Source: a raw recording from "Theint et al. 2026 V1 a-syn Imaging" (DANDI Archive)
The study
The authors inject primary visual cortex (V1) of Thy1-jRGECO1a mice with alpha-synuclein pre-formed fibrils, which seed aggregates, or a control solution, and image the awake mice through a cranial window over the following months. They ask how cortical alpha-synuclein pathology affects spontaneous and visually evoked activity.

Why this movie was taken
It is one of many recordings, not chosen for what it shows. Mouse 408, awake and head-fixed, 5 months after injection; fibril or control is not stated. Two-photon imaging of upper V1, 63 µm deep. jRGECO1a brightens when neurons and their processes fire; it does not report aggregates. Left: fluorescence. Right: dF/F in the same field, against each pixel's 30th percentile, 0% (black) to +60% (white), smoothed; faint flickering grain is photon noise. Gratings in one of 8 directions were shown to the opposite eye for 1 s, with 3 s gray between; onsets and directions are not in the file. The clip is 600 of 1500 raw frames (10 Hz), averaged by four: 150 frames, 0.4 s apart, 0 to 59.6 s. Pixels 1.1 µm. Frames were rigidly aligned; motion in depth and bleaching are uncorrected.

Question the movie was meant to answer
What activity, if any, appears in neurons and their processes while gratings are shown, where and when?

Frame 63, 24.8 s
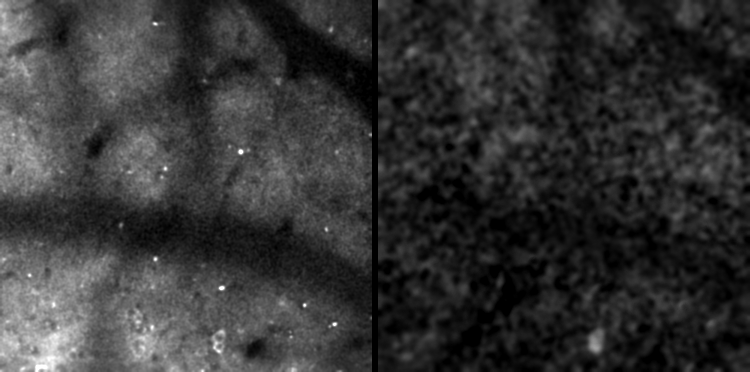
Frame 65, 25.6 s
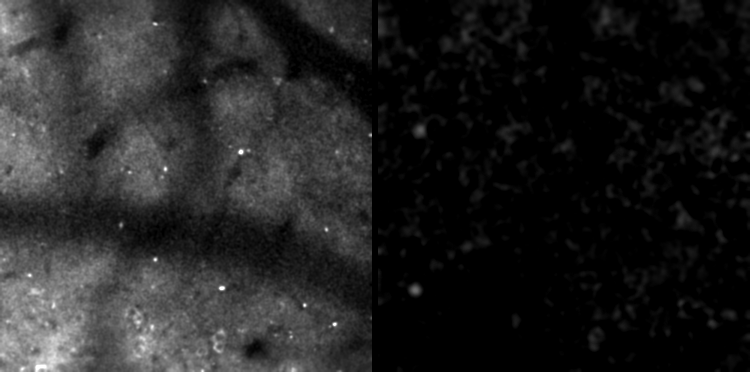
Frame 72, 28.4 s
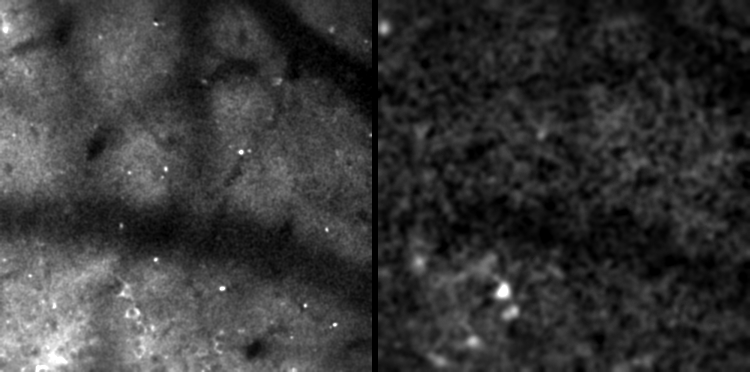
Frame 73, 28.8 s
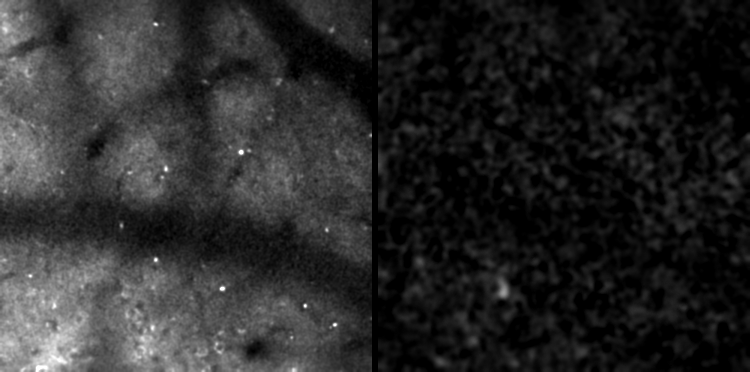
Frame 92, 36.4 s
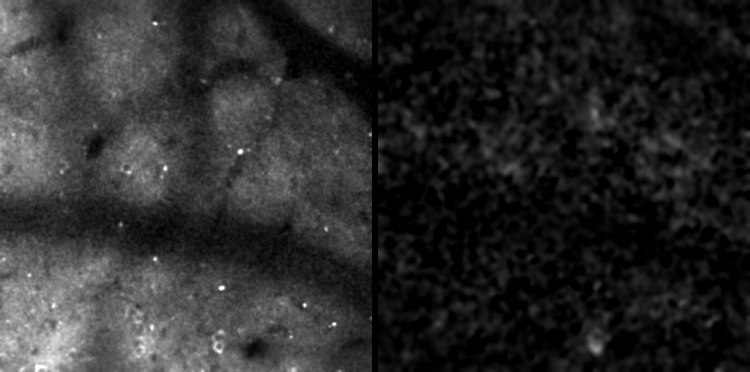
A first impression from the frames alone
A group of processes and a wedge-shaped structure lights twice in the same order, 3.6 s apart, and the ring joins only once. Seen: the left-edge site, vessel-border spot and branching process lead, and the wedge peaks about 0.4 s later (28.0-28.4 s and 31.6-32.0 s) while most neuropil is low. The adjacent ring is bright at 28.4 s and absent at 32.0 s, so the repeat is not a simple copy of the whole patch. A site matching the wedge's position was also active at 2.8-3.2 s, apparently without the rest of the group. Inference: the processes may carry input that reliably recruits the wedge and only sometimes the ring. Alternatives are parts of one arbor with a delayed dendritic event, or a response to two successive gratings. A lag of one averaged frame is long for direct conduction, which suggests build-up over a burst or a polysynaptic path.

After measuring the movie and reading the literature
Small cell group flashes twice, wedge peaking last
In a mouse's visual cortex a bright spot and a distant site lit up twice just before a small wedge-shaped structure peaked, but the wedge also lit up twice without that lead, so two brief repeats do not show that one recruits the other.

The missing tests come first. The 10 Hz frames, grating times and a z-stack are not available, and a test for onset order came out against it in one of the two bouts.

The events themselves are real calcium signals. At 28 s and again at 31.6 s, a spot at the lower border of the large vessel and a site at the far left edge rise by 32-43%, and a small wedge peaks one averaged frame later at 64% and 54%, against noise of 4-5%. The branching process leads only in the second bout and ties in the first. The dark-centred ring, which looks like a cell body, rises with the wedge in the first bout (29%) and stays within noise in the second. Registration residuals and constant puncta rule out motion or focus as the main source.

The lag is less secure than the peaks. The wedge's centroid is 0.20-0.29 s later. Letting duration and decay vary, a common start explains the first bout about as well, while the second prefers a later wedge. Averaging could turn longer firing or a small offset into a one-frame shift, and both bouts fall at a similar phase of the averaging bins.

The claim that the processes recruit the wedge is not supported. Only two of four clear wedge events follow the leaders. At 2.8 s the wedge fires while they are flat. At 26.4 s the spot peaks after it, and part of the branch lights with it, without lead. Two of four clear edge events precede the wedge. A site-blind search did single out these pairs (circular-shift p=0.010), but both depend on the same two bouts, and jittering events by one frame gives p=0.11.

My preferred inference is shared drive during a short active period, because a site 260 µm away leads with the spot. Its source is untested: the 3.55 s spacing is close to but shorter than the 4 s grating cycle, and no stimulus clock could be recovered. A single arbor is not excluded, since a process may run from wedge to branch, but the measurement fails in the second bout.

The field is not present in the two same-mouse movies viewed, and generic ordered repeats exceed shuffles in one of four movies, uncorrected. The source paper could not be opened. The nearest paper opened, PMC8376248, already reports recurring ensembles and sequences in awake mouse V1. What remains is one two-bout example in one mouse.

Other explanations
1. Responses to two successive gratings (about 0.17). For: spacing near the 4 s cycle. Against: fitted spacing is about 3.55 s, so latency or phase would have to shift by about 0.45 s; folding global brightness at 4 s did not stand out. Onsets are not in the file: untested.
2. Leaders recruit the wedge through synapses (about 0.05). For: 2 of 2 strong spot events precede it. Against: 2 of 4 wedge events lack the lead, the order reverses for the spot at 67-68, bout 1 fits a shared onset, and a site 260 µm away leads as well.
3. One arbor with a delayed dendritic event (about 0.08). For: a thin process seems to run from wedge toward branch in frame 72, line profile z=4.0; the branch's left part lights with the wedge at 67; coincident tuft peaks can be offset by up to 1 s (PMC6974354). Against: the first link measurement was 0.7% at frame 72 (its surround may include the wedge); the profile is only 2.7 at 81 against 2.8 at an unrelated frame; the branch is under 2 SD at frame 8. A z-stack is not available.
4. Chance order within a bout (about 0.15). For: jitter of 1 frame gives p=0.11.
5. Acquisition or processing (about 0.03 for the events). Motion and focus controls are clean. Averaging four frames cannot create the events, but can turn a small offset or longer firing into a one-frame peak shift. The bouts are nearly nine frames apart, so both fall at a similar phase of the averaging bins and are not independent checks of the lag. Excerpting 600 of 1500 frames limits the count.

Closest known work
Nearest: PMC8376248 (passages opened). Same: two-photon in awake mouse V1, repeating coactive groups, and temporal sequences within about 1 s found with seqNMF and persisting across days. Differs: many layer 2/3 somata with statistics. What is left as new is only this one two-bout example in one mouse.
PMC6974354 (passages opened): V1 layer 5 tuft imaging; coincident tuft peaks can be offset, about 3% branch-specific events. Differs: traced single neurons, no order between cells.
PMC6181368 (passages opened): same indicator mice; half-decay 110-180 ms under anaesthesia, shorter than one averaged frame. No ordered events in the passages read.
PMC8643497 (passages opened): striatal fibril injection raises whisking-related correlations in S1. Differs: no repeated order in the passages read; treatment here unknown.
PMC5519560 (not opened, search summary only): coherent V1 neuropil modulation during gratings.

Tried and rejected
- Recovering grating times by folding global brightness at 6-15 frames: period 10 gave 0.10 of the variance, period 14 gave 0.14; no clock found.
- Fixed one-step onset fit as proof of order: a shared onset with free duration and decay fits bout 1 about as well.
- Circular-shift p of 0.0 for edge, spot and branch against wedge: depends on the same two bouts, so not used as independent evidence.
- Wedge-branch link: 0.7% at frame 72 by region, then z=4.0 at 72 and 2.7 at 81 by profile; not established. Wedge-ring link: z=-0.3 at frame 72, none found although a line to the ring seems visible.
- Ring as follower of the wedge: p=0.21; it also rises at 101, 114, 146 without the wedge.
- Not run because the data are not available here: 10 Hz traces over 1500 frames, stimulus alignment, z-stack.

